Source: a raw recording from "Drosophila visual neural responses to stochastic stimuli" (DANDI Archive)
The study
The authors image neurons of the motion-detection circuit in the optic lobe of living Drosophila viewing visual stimuli. They change ion channel expression in single cell types to ask how input timing bears on the speed tuning of the direction-selective T4 and T5 cells.

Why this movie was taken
It is one of many recordings of Mi1, an excitatory medulla input to T4. This female is a control with no manipulation listed; other flies carry NaChBac or extra slowpoke channel in Mi1. One panel shows two-photon fluorescence (930 nm excitation) of Mi1 axons with GCaMP6f, brighter when calcium rises. The clip is 59.69 s from within a longer recording (raw frames 5793-6572 of 11577), 195 frames about 0.31 s apart, each averaging 4 raw frames, so faster changes are blurred. Times assume 13 Hz; the series header says 3 Hz, taken to be an error. The stimulus during the clip and the scale are not recorded. Stored frames appear already motion-corrected; bleaching is uncorrected. Smoothing is 1 px and contrast fixed, so brightness cannot be compared between movies. Horizontal stripes or uniform flicker are probably stray stimulus light. The picture may be rotated or mirrored.

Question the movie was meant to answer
How does calcium in control Mi1 axons vary over time during visual stimulation?

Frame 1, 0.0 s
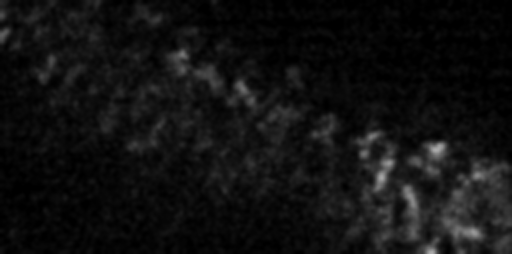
Mi1 is a columnar neuron of the medulla, with about one cell per column, so each cell samples roughly one point of visual space. From other work, the lamina cell L1 hyperpolarizes to light and releases less glutamate. This relieves ON neurons of inhibition through GluClα, so Mi1 depolarizes to brightening. The inversion is distributed, though: Mi1 still responds when it alone lacks GluClα, and GABAergic inhibition through Rdl contributes (PMC6845231). Mi1 voltage spreads to terminals in layers M9-M10, where calcium entry drives acetylcholine release onto T4. T4 compares this input with slower or spatially offset ones, so the time course of Mi1 calcium should matter for speed tuning. NaChBac or extra slowpoke would alter that time course; this fly supplies the unmanipulated reference.

Here GCaMP6f outlines a slanting chain of separate patches, probably the terminals of neighbouring columns along one edge of the medulla terminal layer. The dimmer, diffuse signal on one side of the chain is probably the rest of that layer, since other control flies show a similarly broad band of terminals with thin axons reaching it from that side. At the brighter end, slender neurites lie beside a broad, mottled region whose identity I can't settle. Most patches are only modestly bright, which would fit low to moderate calcium, but a single frame cannot separate calcium from differences in indicator expression or focal depth. Changes within each terminal over time will have to show its activity.

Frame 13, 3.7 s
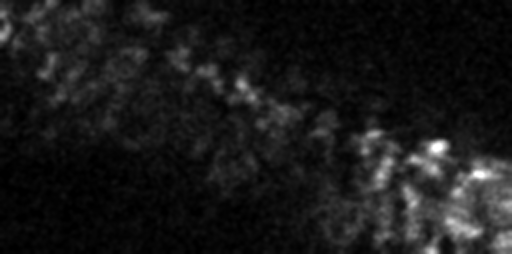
Mi1 terminals probably take in calcium first as a brief shared pulse, then as a slower rise that is strongest at the brighter end of the row. After a small dip at 0.6 s, GCaMP6f brightens together in most patches at 2.5 s and is back near its starting level one sample later, at 2.8 s. The brightest compact terminal then climbs steadily and is strongest at 3.7 s, about twice its starting level, along with the mottled region, which also doubles. The ring of branches and the elongated terminal beside the compact one recover part or all of their 2.5 s level by 3.4 s.

The pulse would fit many columns depolarizing briefly to a common brightening, with voltage-gated channels admitting calcium. The later rise would fit each Mi1 following light at its own point in space, but without the stimulus record this is a guess. Slight tissue movement in depth could also contribute, since the mottled region gains as much as the compact terminal. The mid-row terminals gain less, by about half or not at all, so this is not a uniform gain.

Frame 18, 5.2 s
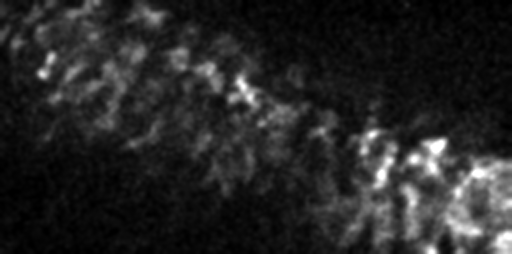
Mi1 terminals along most of the row probably take in calcium together late in this interval. GCaMP6f changes little or unevenly until 4.6 s, then brightens at 4.9 s and more at 5.2 s, with no peak yet visible. The mid-row terminals, which had gained less before, now join in, as do the small paired terminal and fine neurites at the dim end. At the brighter end the elongated terminal brightens, and the compact one, already bright, spreads its signal into the adjoining branches.

A rise shared by so many columns fits a widespread brightening or another common input that depolarizes Mi1 and opens voltage-gated calcium channels. Its spread over at least two frames suggests calcium building up, although indicator kinetics and frame averaging also slow it. The dark background rises only slightly, far less than the terminals, so stray light can add little. A small focus shift could still help reveal the thin neurites, but most terminals hold their shape and position.

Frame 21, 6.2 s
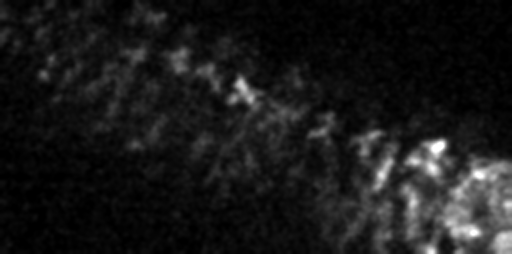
Mi1 terminals probably clear the calcium they gained in the shared rise, making 5.2 s its peak at this sampling. GCaMP6f falls along most of the row by 5.5 s and sinks further by 6.2 s. The decline is deepest at the dim end, where the small paired terminal and its neighbouring neurites fade almost into the surround. The brightest mid-row terminal loses less, and at the brighter end the compact terminal stays strong while the neighbouring ring of branches thins to an elongated strand.

A fall over about a second would fit Mi1 repolarizing, calcium channels closing, and pumps and exchangers removing calcium, with indicator unbinding adding some lag. Renewed L1 glutamate release on dimming could drive this, but that is a guess. The uneven retention may reflect different local input or resting brightness. The surround also darkens slightly after 5.2 s, but uniform light cannot explain such unequal losses.

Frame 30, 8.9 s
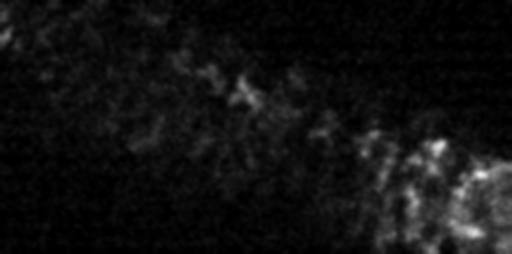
Mi1 terminals probably take in a second, smaller shared pulse of calcium, then drop abruptly. GCaMP6f in the brightest mid-row terminal climbs back by about a quarter to 7.7-8.0 s, while the next mid-row terminal, the upper spot of the ring and the elongated patches below the row gain more sharply at 7.7 s. Most structures slip by 8.6 s and fall hard at 8.9 s, when the mid-row, the ring and the dim end are near half their 8.0 s level. The compact terminal at the brighter end, which resisted the earlier decline, loses about a tenth in that last step and its branches more. The mid-row and the compact terminal nevertheless remain above their level of the first second.

A drop shared by so many columns would fit a common dimming that restores L1 inhibition and closes Mi1 calcium channels, letting extrusion dominate. That remains a guess, because the mottled region also fades and its interior darkens inside a brighter rim, so a focus shift or loss of collected light could contribute. One small patch at the far dim edge instead brightens from 8.0 to 8.9 s. Uniform loss cannot explain that, though local calcium entry or tissue moving into view could.

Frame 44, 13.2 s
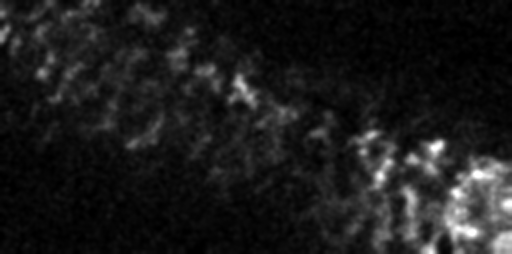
Mi1 terminals probably refill with calcium in two steps, with a relapse between them. GCaMP6f rebounds along most of the row by 9.5 s, drops again by 10.5 s, when the compact terminal at the brighter end is even dimmer than at 8.9 s, then recovers unevenly from 11.1 to 13.2 s. The brightest mid-row terminal follows this course, and fine neurites and small patches at the dim end stand out by the close.

Repeated rises and falls shared across columns fit Mi1 being driven up and down by a varying common input, with calcium entry alternating with extrusion. The quick rebound shows that the 8.9 s drop was brief, not a lasting loss of focus or of indicator. Still, the mottled region swings in step and gains bright spots at its edge, so it may share this drive or, alternatively, all may share a depth shift. One small patch beside the brightest mid-row terminal fades as others brighten, which a uniform gain cannot explain.

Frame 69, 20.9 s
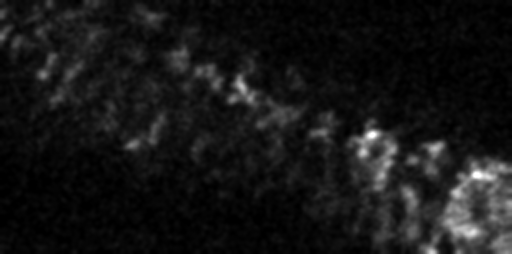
Mi1 terminals probably hold raised calcium for several seconds, with shared ripples, then lose it together and abruptly. GCaMP6f stays high or gains in most terminals through 15.7 s. The dim-end neurites fade by 17.2 s, while the mid-row terminals and the compact terminal near the mottled region stay bright to 18.8 s, when the dim end briefly brightens too. One sample later, at 19.1 s, nearly every structure has lost about a third of its signal. At 20.9 s some dim-end neurites partly recover, but the compact terminal remains weak.

The early fade at the dim end would fit neighbouring columns, each sampling its own point in space, receiving different light histories; the 19.1 s fall fits a common drive ending, so that extrusion outpaces entry. Sustained calcium would need entry to balance extrusion, and the ripples suggest repeated entry rather than one steady level.

The ring of branches does not act as one. Its lower limb fades from about 17 s and again at 19.1 s, while its upper spot brightens to 18.5 s and stays bright. This could mean two different cells. The mottled region also loses bright spots, so a tilt or depth shift may contribute.

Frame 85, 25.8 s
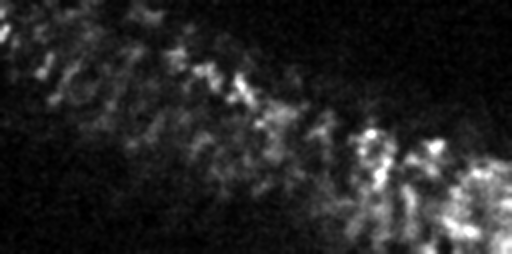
Mi1 terminals probably reach a deep shared calcium low at 21.5 s, refill along the row by 22.8 s, then split: the two ends stay high while the mid-row empties, until nearly the whole row takes in calcium together at 25.8 s. GCaMP6f in the brightest mid-row terminal falls to less than half its 20.9 s level by 21.5 s, and the compact terminal and the ring fall too. The outermost patches at the far dim edge more than double in that same sample. The row rebounds at 21.8 and 22.5-22.8 s, the mid-row included. From 23.1 s the mid-row sinks and stays weak, with small fluctuations, while the edge patches, the ring and the compact terminal remain bright. At 25.8 s the mid-row doubles, the diffuse processes beside it fill in, and the ring and compact terminal gain by about a third, while the edge patches dim.

The opposing changes would fit columns receiving different local light, and the shared rises a common input that opens Mi1 calcium channels; both are guesses without the stimulus. The ring keeps its outline as its lower limb recovers, which favours calcium as the cause. The mottled region also brightens at 25.8 s, so a depth shift may add to the final rise, but the unequal and opposite changes rule out a uniform gain.

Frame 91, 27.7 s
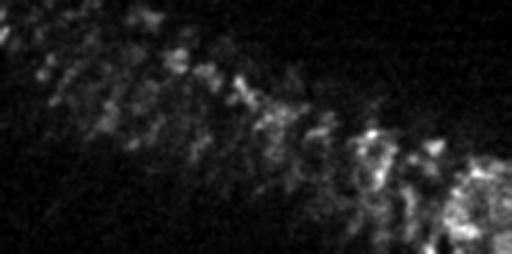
Mi1 terminals probably clear much of the calcium from the shared rise, making 25.8 s its peak at this sampling. GCaMP6f dims along most of the row by 26.5 s, including the brightest mid-row terminal, the ring of branches and the compact terminal near the mottled region. Several terminals partly rebound around 27.1 s, then weaken again by 27.7 s. The diffuse processes below the mid-row fade by 26.8 s and stay dim.

This would fit the calcium channels closing and extrusion dominating, interrupted by a brief entry as Mi1 input fluctuates. That entry is weaker than the first in most terminals but not all: the terminal toward the dim end of the bright chain rises about a quarter above its 25.8 s level at 27.1-27.4 s before settling back near it, and a patch among the nearby diffuse processes ends brighter than at 25.8 s. Different light histories per column could explain this.

The ring and compact terminal keep their outlines while dimming, which favours calcium over a large depth shift. The mottled region loses an edge spot at once, so a small shift remains possible.

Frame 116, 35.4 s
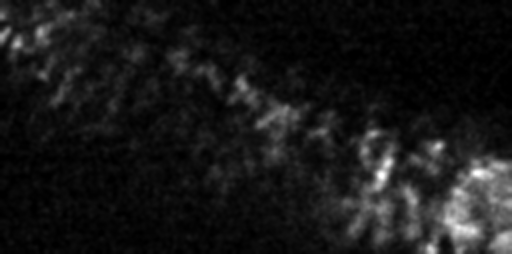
Mi1 terminals probably lose calcium in sequence, reach a shared low at 31.1 s, then refill together in a strong surge that peaks at 33.2 s. The bright end empties first: GCaMP6f in the compact terminal near the mottled region sinks to its minimum by 31.1 s, while the mid-row and the terminal toward the dim end of the bright chain stay bright to about 30.5 s. From 32.0 s the row refills. By 33.2 s most structures have roughly doubled since 31.1 s, the mid-row included, and the small paired terminal at the dim end has risen fourfold. The row then clears, steeply by 35.1 s in the mid-row and the diffuse processes below it, while the lower limb of the ring stays bright and its upper spot does not.

The size and breadth of this surge fit a common depolarization opening Mi1 calcium channels, though the stimulus is unknown. Local differences persist: at the far dim edge the outermost patches fade through the surge, whereas their neighbours just inward triple and outlast it. The opposite courses of such close patches favour different cells with different light histories over tilt. The ring's limbs may likewise belong to different Mi1 cells, since they now diverge in the opposite sense to 17.2 s. The mottled region brightens with the row but keeps its outline, arguing against a large depth shift.

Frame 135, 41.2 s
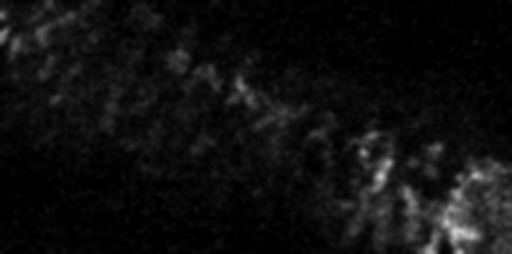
Mi1 terminals probably take in calcium together once more, peaking at slightly different times, then clear it at different rates. GCaMP6f in the compact terminal near the mottled region is brightest at 35.7 s, the ring at 36.0 s, and the mid-row terminal toward the dim end at 36.6 s. By 37.2 s the compact terminal has lost most of its gain and stays weak. Of two adjoining mid-row terminals, the broader one ends a general decline low, while its neighbour toward the dim end brightens again at 39.1 and 40.3-40.6 s.

A second, partial entry probably produces the 39.1 s rise: the outermost patches at the far dim edge more than triple between 38.5 and 39.1 s, and both limbs of the ring and the brightest mid-row terminal gain too, without the compact terminal. After a small shared bump at 40.6 s, most structures dim by 41.2 s. A brief shared input followed by different light in each column would fit, though the stimulus is unknown. The ring's limbs now rise and fall together, as common drive would make even separate cells do. The mottled region fades while keeping its rim, so slow loss of collected light, bleaching or a slight depth shift may add to the decline.

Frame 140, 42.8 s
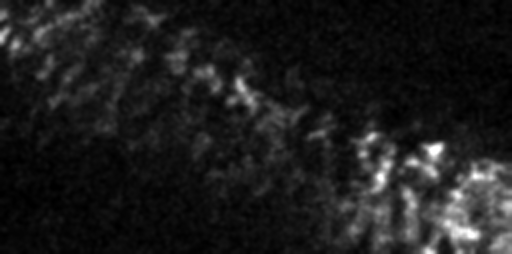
Mi1 terminals probably reach another calcium low, then take in calcium together and abruptly. GCaMP6f sinks along the mid-row and in most dim-end neurites until about 42.2 s, recovers slightly at 42.5 s, then jumps within one sample at 42.8 s along nearly the whole row. The compact terminal near the mottled region, left out of the 39.4 s rise, starts earlier. It edges up while the mid-row is still low, and ends far above its starting level, with its adjoining branches now distinct.

This would fit a common depolarization opening Mi1 calcium channels, with stronger or earlier local drive in the compact terminal's column; the stimulus is unknown. The rebound makes bleaching an unlikely main cause of the preceding decline.

The mottled region also brightens and sharpens as its dark centre returns, so better focus or less motion blur may exaggerate the jump. However, the elongated patch below the mid-row barely exceeds its 41.2 s level, and the compact terminal gains disproportionately, so a uniform gain cannot explain it all.

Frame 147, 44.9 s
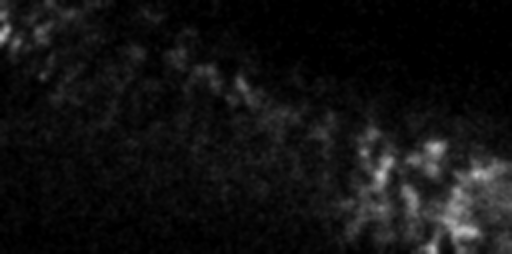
Mi1 terminals probably keep their calcium raised for about a second after the abrupt entry, then clear it at unequal rates. GCaMP6f stays high along most of the row through 43.7 s, while the compact terminal near the mottled region is brightest at about 42.8-43.1 s and already declining by 43.4 s. Between 43.7 and 44.3 s the mid-row terminals, the diffuse processes below them and the dim-end neurites fade together. The ring's lower limb holds its signal longer, to 44.6 s, and a patch at the far dim edge is still bright at 44.9 s.

This would fit common drive ending and extrusion taking over, with local input or slower clearance sustaining some terminals. The 44.3 s fall is probably mostly calcium, because outlines stay sharp as they dim; this also makes sharper focus a weaker explanation for the preceding jump. The last drop at 44.9 s is less secure, since terminals and the mottled region blur together, suggesting tissue movement or a depth shift.

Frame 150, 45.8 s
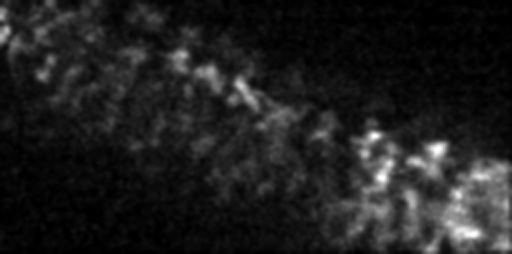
Mi1 terminals probably take in calcium again, in two stages. By 45.2 s GCaMP6f brightens sharply in the compact terminal near the mottled region, its branches and both limbs of the ring. The dimmer mid-row terminals gain less in absolute terms but more in proportion, by about 70% against roughly 45% in the compact terminal. The bright end then levels off, and the branch of the compact terminal nearer the ring weakens a little while its main body stays bright. Between 45.5 and 45.8 s the mid-row terminals, the diffuse processes below them and the small paired terminal at the dim end gain further.

The first step is partly ambiguous at the bright end, because outlines regain sharpness there in the same sample. The mid-row was no more blurred before than after, so its rise is better evidence of real entry, as is the second step, when terminals were already distinct, though the mottled region also brightens. Common depolarization reaching columns with different strength or timing would fit, but the stimulus is unknown. The elongated terminal beside the compact one gains least of the bright-end terminals, so uniform gain is insufficient.

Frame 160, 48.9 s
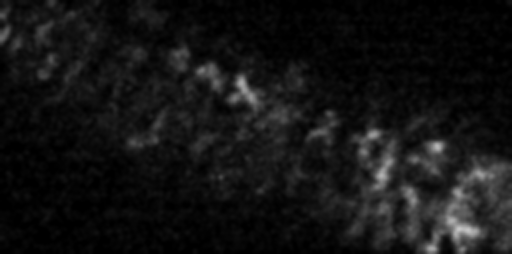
Mi1 terminals probably hold high calcium for one to two and a half seconds, longest in the mid-row, then clear it in two stages. GCaMP6f peaks in the compact terminal and its branches at 46.2-46.5 s, the far dim edge fades from then on, and other dim-end neurites stay bright through 46.8 s. By 47.4 s the dim-end neurites and the compact terminal have begun to fade, but the mid-row terminals and the diffuse processes below them remain high, with small ripples, until 48.3 s. A slight, partial recovery at 48.3 s in the ring's lower limb gives way to a shared drop by 48.9 s. That drop is deep in the compact terminal, its branches, the diffuse processes and the terminal toward the dim end of the bright chain.

This would fit common drive waning, so that extrusion outpaces calcium entry, with a weak top-up before the final fall. The brightest mid-row terminal loses comparatively little, and the elongated patches below the row stand out more than at 45.8 s, so each column probably still has its own input history, though the stimulus is unknown. The mottled region also dims while keeping its rim, so reduced collected light or a small depth shift may deepen the last step.

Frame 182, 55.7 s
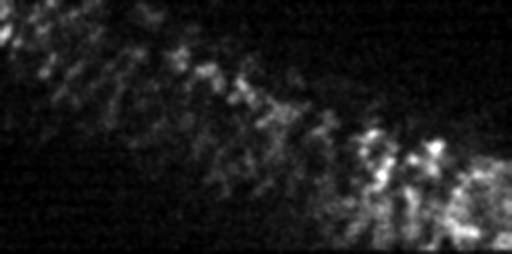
Mi1 terminals probably go through repeated rounds of calcium entry separated by lows, ending in an abrupt shared jump. GCaMP6f is briefly higher in the ring at 49.5-50.2 s, sags to a low at 50.8 s, then rises to about 52.0-52.3 s, most clearly in the dim-end neurites and the compact terminal. By 53.8 s nearly the whole row has faded, with the mid-row close to the surround, while patches at the far dim edge are instead brightening. The row refills by 54.5 s, relapses at 55.1-55.4 s, then gains by about four fifths within one sample at 55.7 s. In the relapse the mid-row falls back almost to its low, whereas the compact terminal keeps much of its gain.

This would fit a common input swinging Mi1 between depolarization with calcium entry and repolarization with extrusion, though the stimulus is unknown. The strong rebounds argue against bleaching. The mottled region dims less in the lows and keeps its outline, so lost light or a depth shift alone explains them poorly.

Recovery is uneven: the brightest mid-row terminal only regains its 48.9 s level and the elongated patches below the row stay below theirs, while the adjoining patch toward the bright end and the far dim edge exceed theirs. Column-specific light histories could cause this, although slight tilt might contribute.

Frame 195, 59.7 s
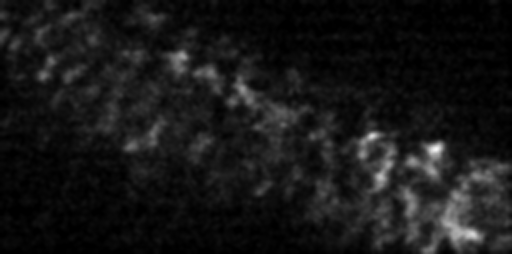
Mi1 terminals probably complete the previous entry at 56.0 s, when GCaMP6f rises in the mid-row, the diffuse processes below it and many dim-end neurites, and then clear calcium unevenly, with brief refills. Signal is already falling at 56.3 s. The far dim edge, bright at 55.7 s, fades by 56.9 s and stays low. A short shared rise at 58.5 s interrupts the decline in the mid-row, the ring's upper spot and the compact terminal. The latter two brighten again at 59.1 s without the mid-row, which instead gains at 59.4 s together with the small paired terminal. Most then dim by 59.7 s. The ring's lower limb weakens overall.

This would fit common drive waning while some columns receive further input, with extrusion dominating elsewhere; the stimulus is unknown. The elongated patches below the row, faint at 55.7 s, are distinct from 56.0 s and strongest near the end, and the small paired terminal recovers as the compact one fades, so uniform loss or bleaching cannot explain everything. The mottled region also dims, so slight focus drift may contribute.

Over the clip, control Mi1 calcium appears to combine repeated shared swings over seconds with differences between columns.

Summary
Mi1 relays brightening to T4. From other work, light relieves L1-driven inhibition, in a distributed way that also uses GABA receptors (PMC6845231); Mi1 depolarizes, and calcium entering its terminals supports acetylcholine release. In this control fly, a layer of probable Mi1 terminals seems to alternate between calcium entry and clearance. GCaMP6f rose together along most of the row to peaks near 2.5, 5.2, 14.2-15.7, 25.8, 33.2, 36.0, 43.1, 46 and 56.0 s. Shared lows came near 10.8, 21.5, 31.1, 42.2 and 53.8 s. The steepest shared rises, at 25.8, 42.8 and 55.7 s, raised most of the tissue by 60-80% within one 0.3 s sample; the steepest falls, at 19.1 and 44.0 s, removed about a third.

Neighbours also diverged. The ends stayed high while the mid-row emptied from 23.1 to 25.5 s, and the bright end emptied before the mid-row from 28 to 31 s. Shared input plus column-specific light history would explain both, but the stimulus is unknown. The shared part could also reflect the fly's state, since walking raises activity brain-wide, cholinergic neurons included (PMC10168698). Terminals recovered after every low, so bleaching was not the main cause. In-plane drift was negligible, but blur at 44.9 s and changes in the mottled region leave room for small depth shifts.

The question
The movie answers partly. Control Mi1 calcium is not steady: it fluctuates over about one to several seconds, with shared swings and differences between terminals. Across the structures followed, about 70% of the sample-to-sample change is common to all, while the far dim edge hardly takes part. Two other control flies also show a large shared component and similar fluctuation times. The rise from 31.1 to 33.2 s, the 25.8 s peak and decline, and the 42.2-44.3 s rise, plateau and fall show the shared part. At 44.9 s the far dim edge is bright while most of the row is low; by 59.7 s that edge is dim and the small paired terminal has recovered.

The movie cannot give response latency, filter shape or speed tuning, because stimulus timing is missing and averaging hides fast events. Nor can it show any effect of NaChBac or slowpoke.

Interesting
1. The far dim edge often opposes the mid-row (21.5, 23-25, 44.9, 53.8 s). It holds two sets of patches, each varying almost as one but nearly independent of the other, which suggests at least two Mi1 cells with their own light history and makes tilt a weak explanation. Confidence is moderate to high in the pattern, low to moderate in the cause. Receptive-field mapping with a calcium-insensitive red marker would test this.

2. The ring is probably two cells. Its upper spot and side vary together, and its lower limb varies with strands below it instead; the lower-to-upper brightness ratio falls to 0.7 near 20 s and exceeds 2 at 35.1 s. By contrast, the compact terminal and its branches vary as one unit, probably one Mi1 terminal. Confidence is moderate. Single-cell labelling with calcium imaging would settle it.

3. The mottled region brightens and dims closely with the row, though by smaller fractions, while its bright rim and dark centre come and go. It could be another Mi1-bearing structure sharing the drive, or report focus. Confidence is low. A volume stack would identify it, and a red marker would show whether its swings persist after motion correction.

